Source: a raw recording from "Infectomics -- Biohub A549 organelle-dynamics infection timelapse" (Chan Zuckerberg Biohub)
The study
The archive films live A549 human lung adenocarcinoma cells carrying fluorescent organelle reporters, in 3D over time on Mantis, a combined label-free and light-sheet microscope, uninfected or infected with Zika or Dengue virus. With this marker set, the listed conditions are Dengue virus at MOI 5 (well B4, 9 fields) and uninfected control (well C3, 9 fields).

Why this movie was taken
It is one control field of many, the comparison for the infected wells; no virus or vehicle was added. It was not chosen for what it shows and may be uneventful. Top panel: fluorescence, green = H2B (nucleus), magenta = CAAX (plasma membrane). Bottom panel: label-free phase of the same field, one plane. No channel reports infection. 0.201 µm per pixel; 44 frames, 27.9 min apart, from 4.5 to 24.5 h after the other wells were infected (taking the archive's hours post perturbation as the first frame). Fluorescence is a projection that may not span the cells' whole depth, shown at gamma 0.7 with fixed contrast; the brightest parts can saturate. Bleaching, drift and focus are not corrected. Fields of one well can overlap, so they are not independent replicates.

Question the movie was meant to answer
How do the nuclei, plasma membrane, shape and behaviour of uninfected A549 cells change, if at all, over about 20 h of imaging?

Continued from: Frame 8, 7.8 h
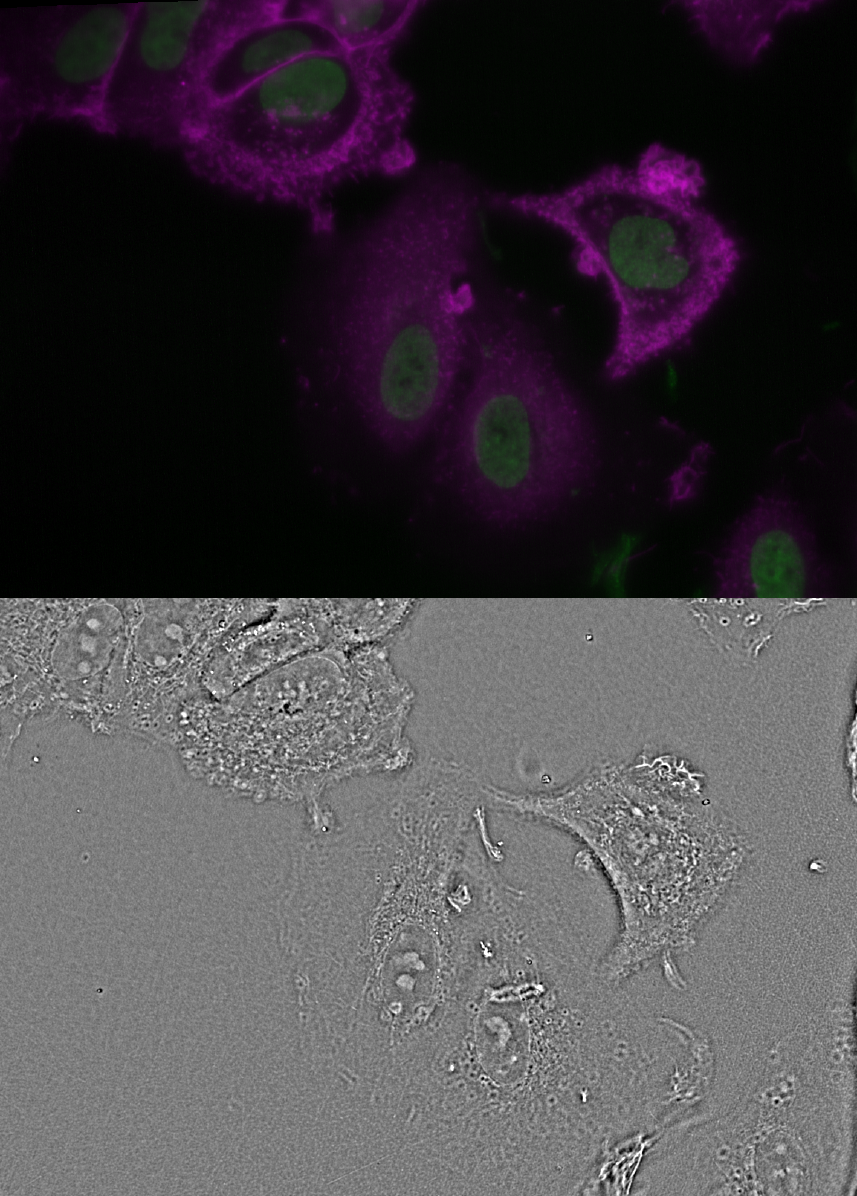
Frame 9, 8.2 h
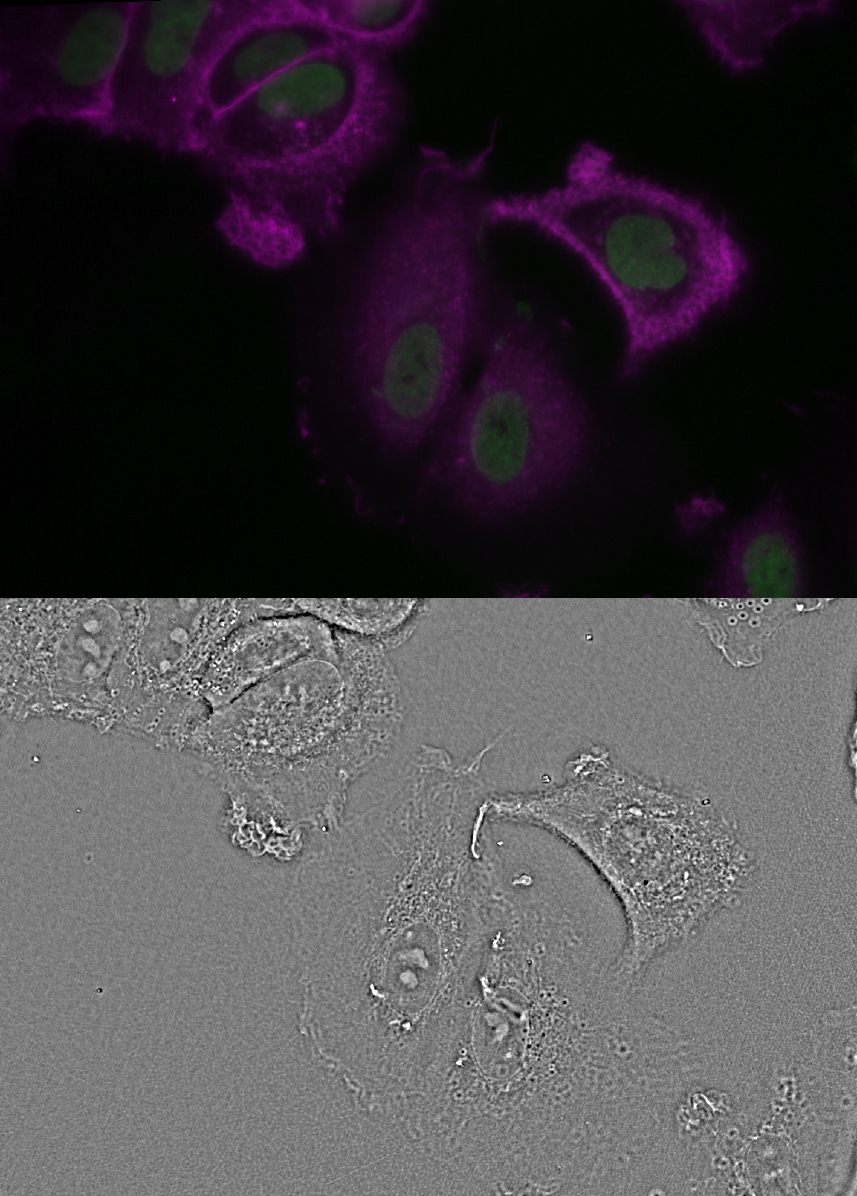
The island-edge cell has shifted its protrusion again, now to its lower free margin. A folded, CAAX-rich lobe about 14 µm across, dense in phase, stands beyond a thin lamella. The corner ruffle of 7.8 h is gone and that flank has drawn back a few micrometres, so one front again grows as another fades.

The upper spread cell has become active at both ends. CAAX-rich folds and a fine thread now mark its tip, and a broken line of small ruffles traces its far margin, matched by a fringed edge in phase. The thread could be a filopodium or a retraction fibre. The ruffle between the spread cells has gone.

The polarized cell has lost its large crown and carries a smaller ruffle about 13 µm nearer its arm, which is brighter in CAAX. The bulge on its taut edge has gone, and its nucleus stays nearly in place.

The ruffle near the lower-corner cell now lies closer to that cell, so its owner is less certain than I suggested. A spur beside the upper spread cell's nucleus matches a phase-bright fibre, probably debris rather than a nuclear bleb; visible nuclei remain in interphase.

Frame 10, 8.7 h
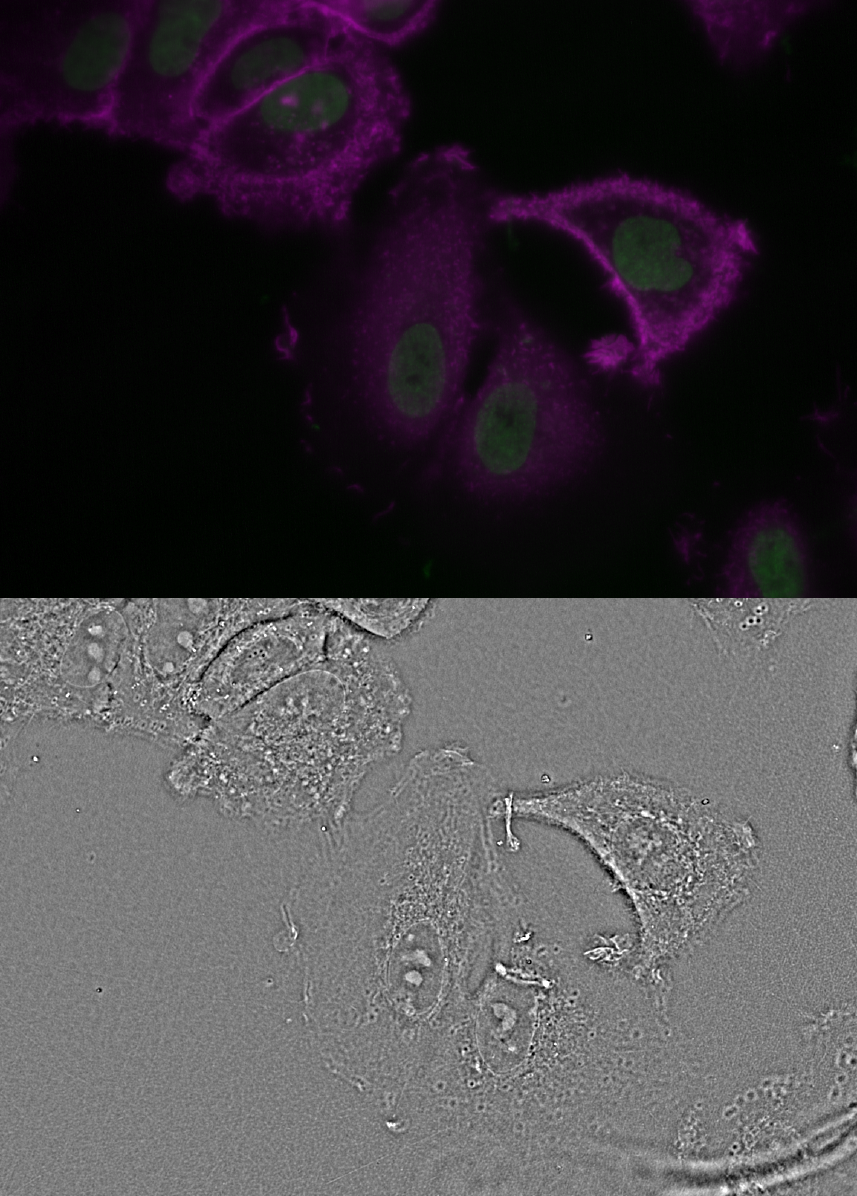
The island-edge cell has given up its large ruffled lobe and spread along its lower side instead. That margin now carries a continuous, CAAX-rich, granule-filled sheet, with only a small ruffle at its outer corner. Cytoplasm and membrane have probably flowed into the thin lamella seen at 8.2 h, so the lobe may have been partly absorbed rather than simply lost.

The polarized cell has switched fronts again. The ruffle near its arm has vanished, and a folded tuft about 8 µm across, dense in phase, now projects into the gap from the end of the taut edge, with a smaller one on the outer flank. That edge stays concave, so contractile tension probably persists beside the new protrusion.

The upper spread cell has replaced its spiky tip and thread with a rounded, ruffle-capped lamella, and its far margin keeps ruffling, including a new curled fold. The spur by its nucleus has gone, supporting debris. All nuclei shift together by about 1 µm, probably drift rather than migration, and visible ones remain in interphase.

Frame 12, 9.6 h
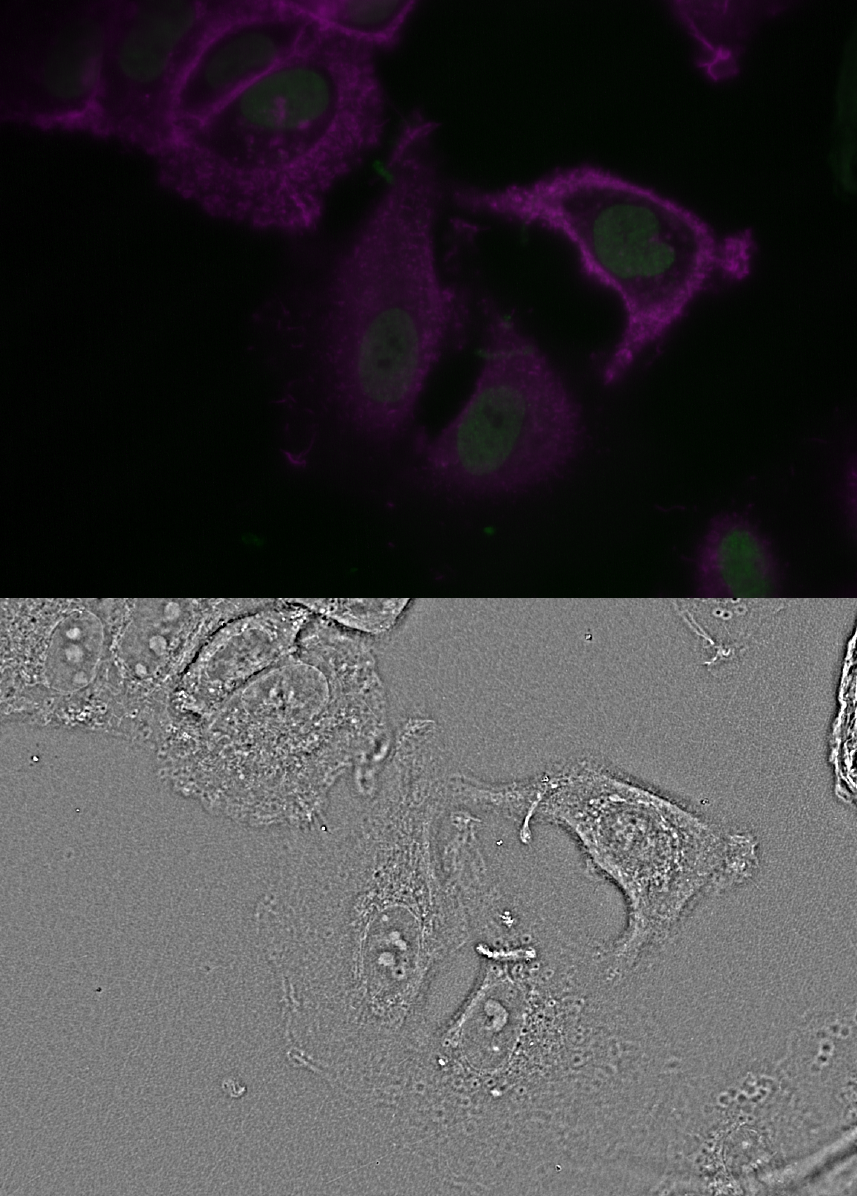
The two spread cells are pulling apart. A clear gap has opened between their bodies in CAAX and phase. Their nuclei are about 4 µm farther apart, a relative change that the shift shared by all cells (about 4 µm, probably drift) cannot explain. Their overlap was therefore probably weakly adherent. The upper one has also lost its broad ruffled tip: it first raised a rounded tuft beside the island, then narrowed to a thin, folded process, as if lamellar adhesions had released while contraction tapered the cell. Most ruffles at its far margin have subsided.

The polarized cell has withdrawn its tuft, briefly bulged from the taut edge, then raised a folded lobe about 6 µm across at its outer corner. The flank beneath now curves inward, leaving three arms around a nearly stationary notched nucleus, so tension probably spans several anchor points.

The island-edge cell has absorbed its corner ruffle into a rounded, spiky margin, and the upper-corner cell has sprouted a CAAX-rich process. Visible nuclei remain in interphase.

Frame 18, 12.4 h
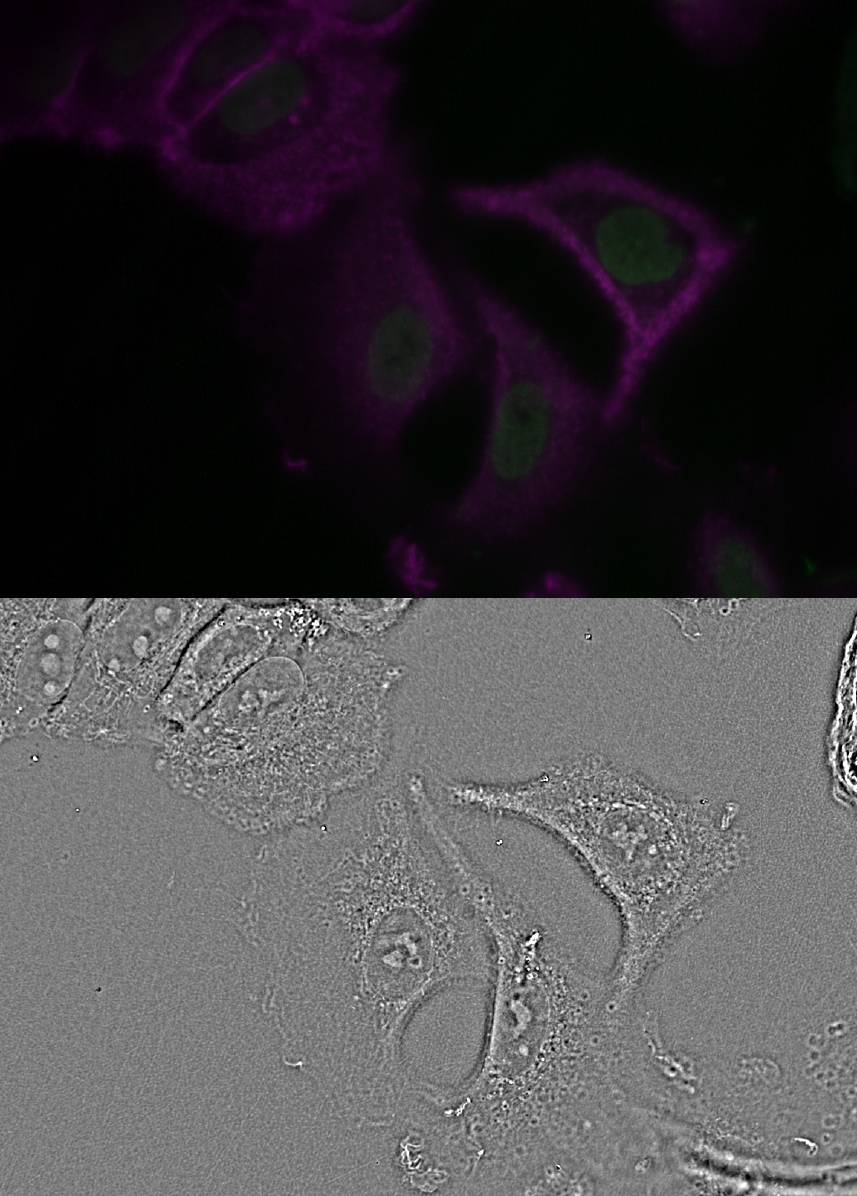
The two spread cells have opened the space between their bodies into a rounded, smooth-edged gap without fully parting. Their nuclei are another 3 µm or so apart, but thin lamellae still seem to meet below the gap in phase, so my "pulling apart" at 9.6 h was too simple. The arched margins, mostly formed by 11.5 h, suggest actomyosin bundles under tension between adhesions.

The lower spread cell has elongated and sent a long, thin process beside its neighbour toward the island. Its nucleus has narrowed and turned along the new axis, probably squeezed by aligned actin. A debris fibre on this cell travelled outward, then about 10 µm back toward the nucleus, perhaps carried by rearward surface flow.

The polarized cell has lost its outer-corner lobe by 10.5 h and lengthened its lower arm by roughly 6 µm, keeping its taut edge and showing little nuclear displacement. CAAX-rich folds have risen near the lower spread cell's far margin. Visible nuclei remain in interphase; general dimming is probably bleaching or defocus.

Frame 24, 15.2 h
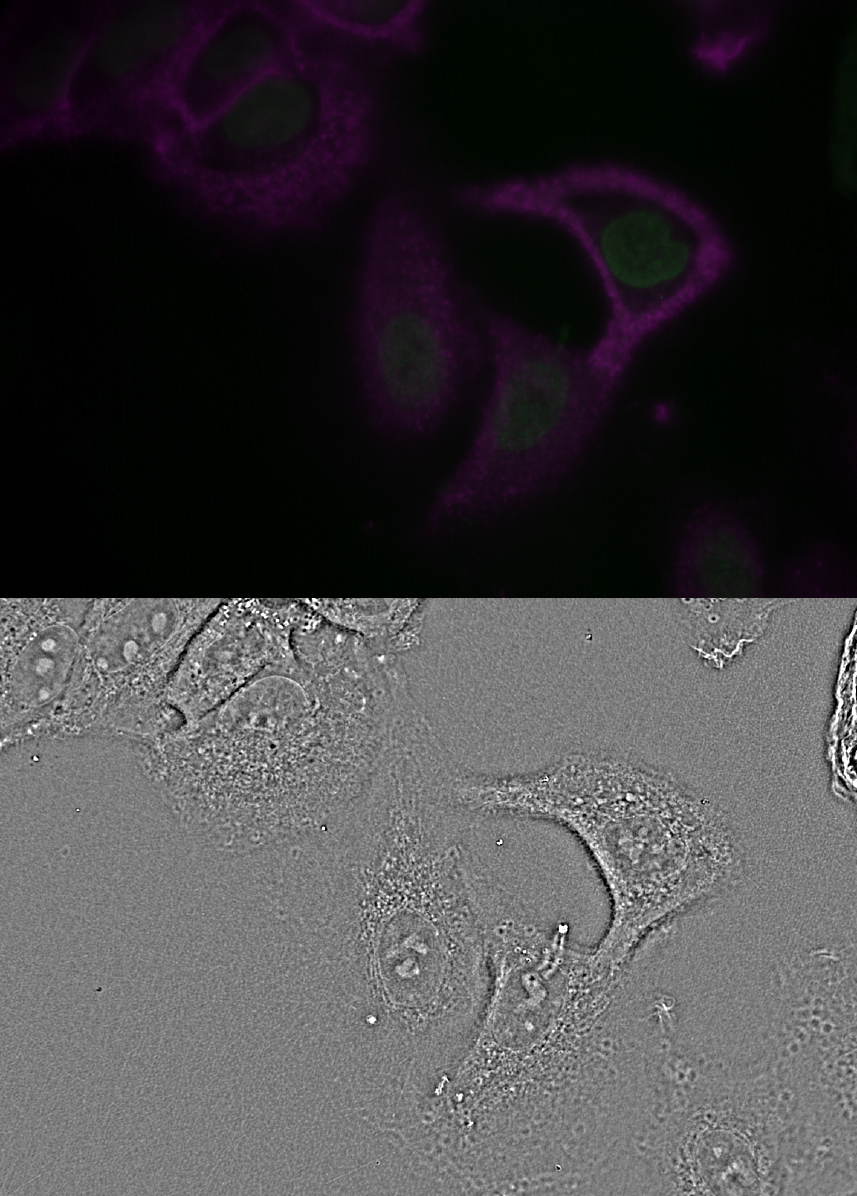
The lower spread cell has changed partners. By 13.8 h it had given up most of its long process toward the island, after a CAAX-rich ruffle rose at 13.3 h on the margin facing the polarized cell. The two now abut: the polarized cell's lower arm has become a short, thick bridge ending on that margin. The lower cell's nucleus has moved about 5 µm that way, tilting and broadening, so tension across the new contact may be pulling it. The polarized cell's taut edge has bowed into a deep arch, as expected of an actomyosin cable between two anchors.

The rounded gap between the spread cells shrank from 13.8 h and is no longer outlined in phase. Thin lamellae probably filled it, so the separation I described was reversible. The upper spread cell's body has narrowed into a spindle, with a thin fringed lamella toward the island.

The island-edge cell pushed out a ruffled lobe at 13.3 h and withdrew it within one interval. Visible nuclei remain in interphase.

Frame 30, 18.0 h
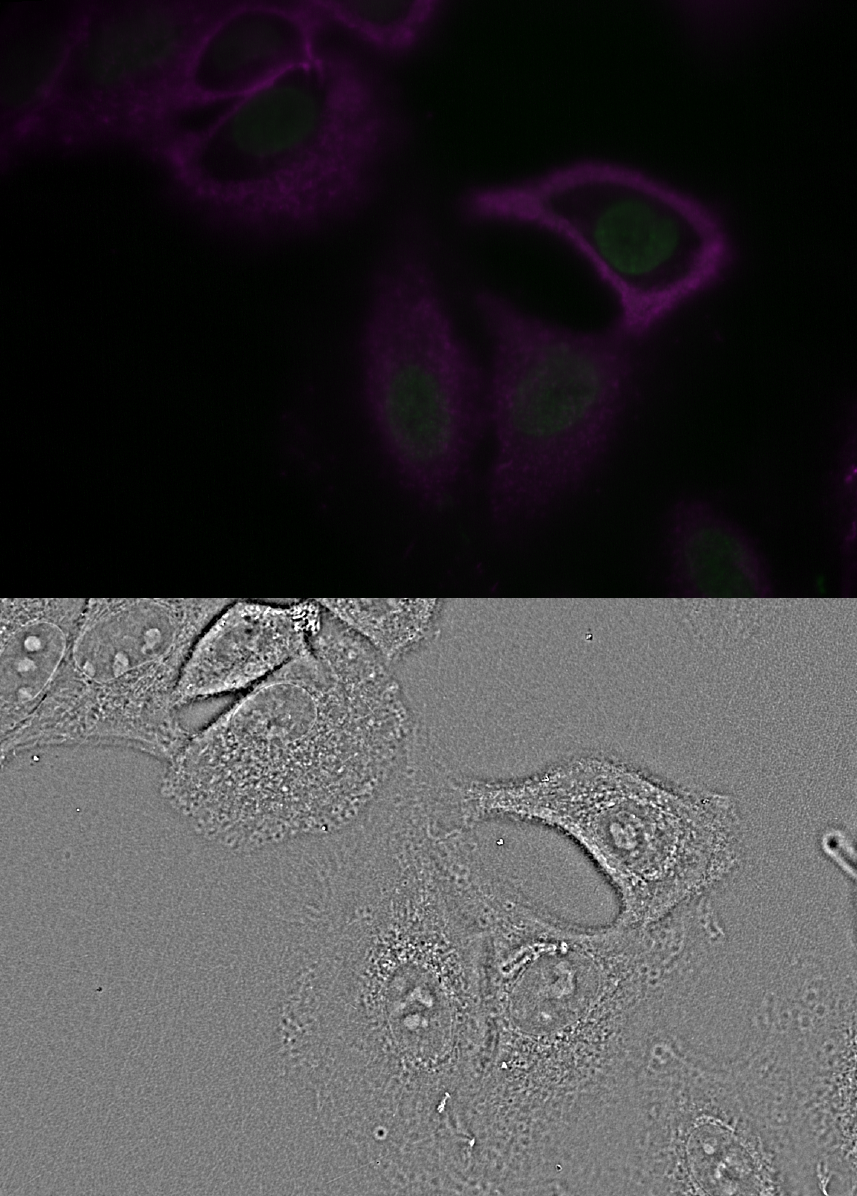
The upper spread cell has switched from searching to persistent migration: its nucleus moved steadily about 11 µm away from the island while island nuclei shifted little, so drift cannot explain it. Phase shows a broad fringed lamella on its outer flank.

The lower spread cell has drawn in its tapered tail and widened. Its nucleus moved about 6 µm, ending some 3 µm closer to the polarized cell's nucleus, and broadened. Pull across their contact could do this, though active spreading could do the same. A CAAX-rich ruffle rose from its margin at 16.1 h and vanished by 16.6 h; thin lamella now borders the gap, leaving a lens-shaped opening. The polarized cell has absorbed much of its lower bridge and its arch has flattened. Its nuclear notch is no longer obvious, through rotation or reshaping.

From 16.1 h a small notch between the island-edge cell and its neighbour widened into a cleft about 10 µm long, and the neighbour became compact and dense in phase. Contraction probably outpulled that part of the junction. Visible nuclei remain in interphase.

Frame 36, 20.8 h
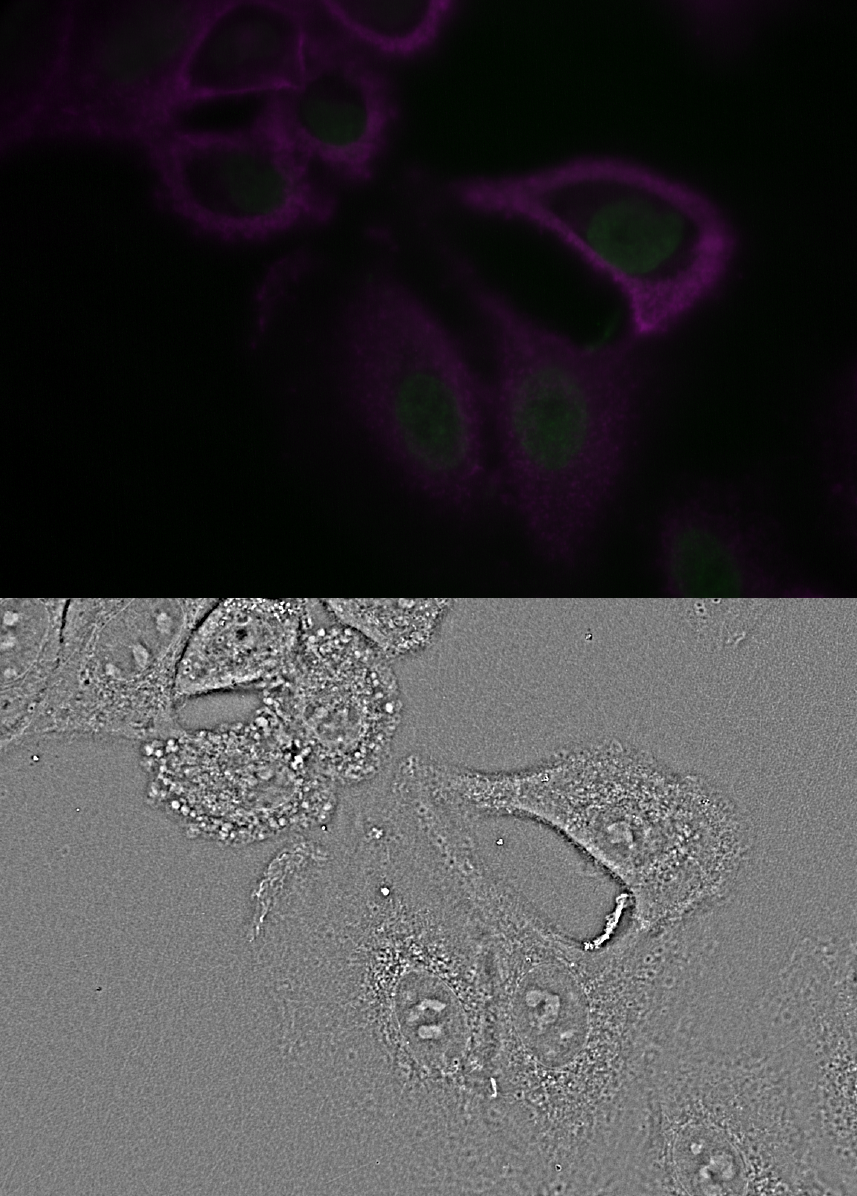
The island-edge cell has divided, the first mitosis in this field. It was still flat at 18.5 h; by 18.9 h it had rounded up, with H2B condensed into a bar, the metaphase plate. By 19.4 h two round daughters lay apart along the axis perpendicular to that plate, so segregation and most of the furrowing fit within one interval. From 19.8 h they flattened behind beaded margins, probably blebs that form as cortical tension eases and adhesions return, and their H2B became compact, rounded interphase-like nuclei. The daughters abut at one end, though abscission cannot be judged. This shows that at least one uninfected cell can still divide after 14 h of imaging.

The former cleft remains as an open space between the lower daughter and its island neighbour, which has broadened and lost density, perhaps because rounding released tension.

The lower spread cell's nucleus has moved back about 4 µm from the polarized cell, weakening my case for sustained pull. The upper one keeps small CAAX-rich ruffles along its outer margin.

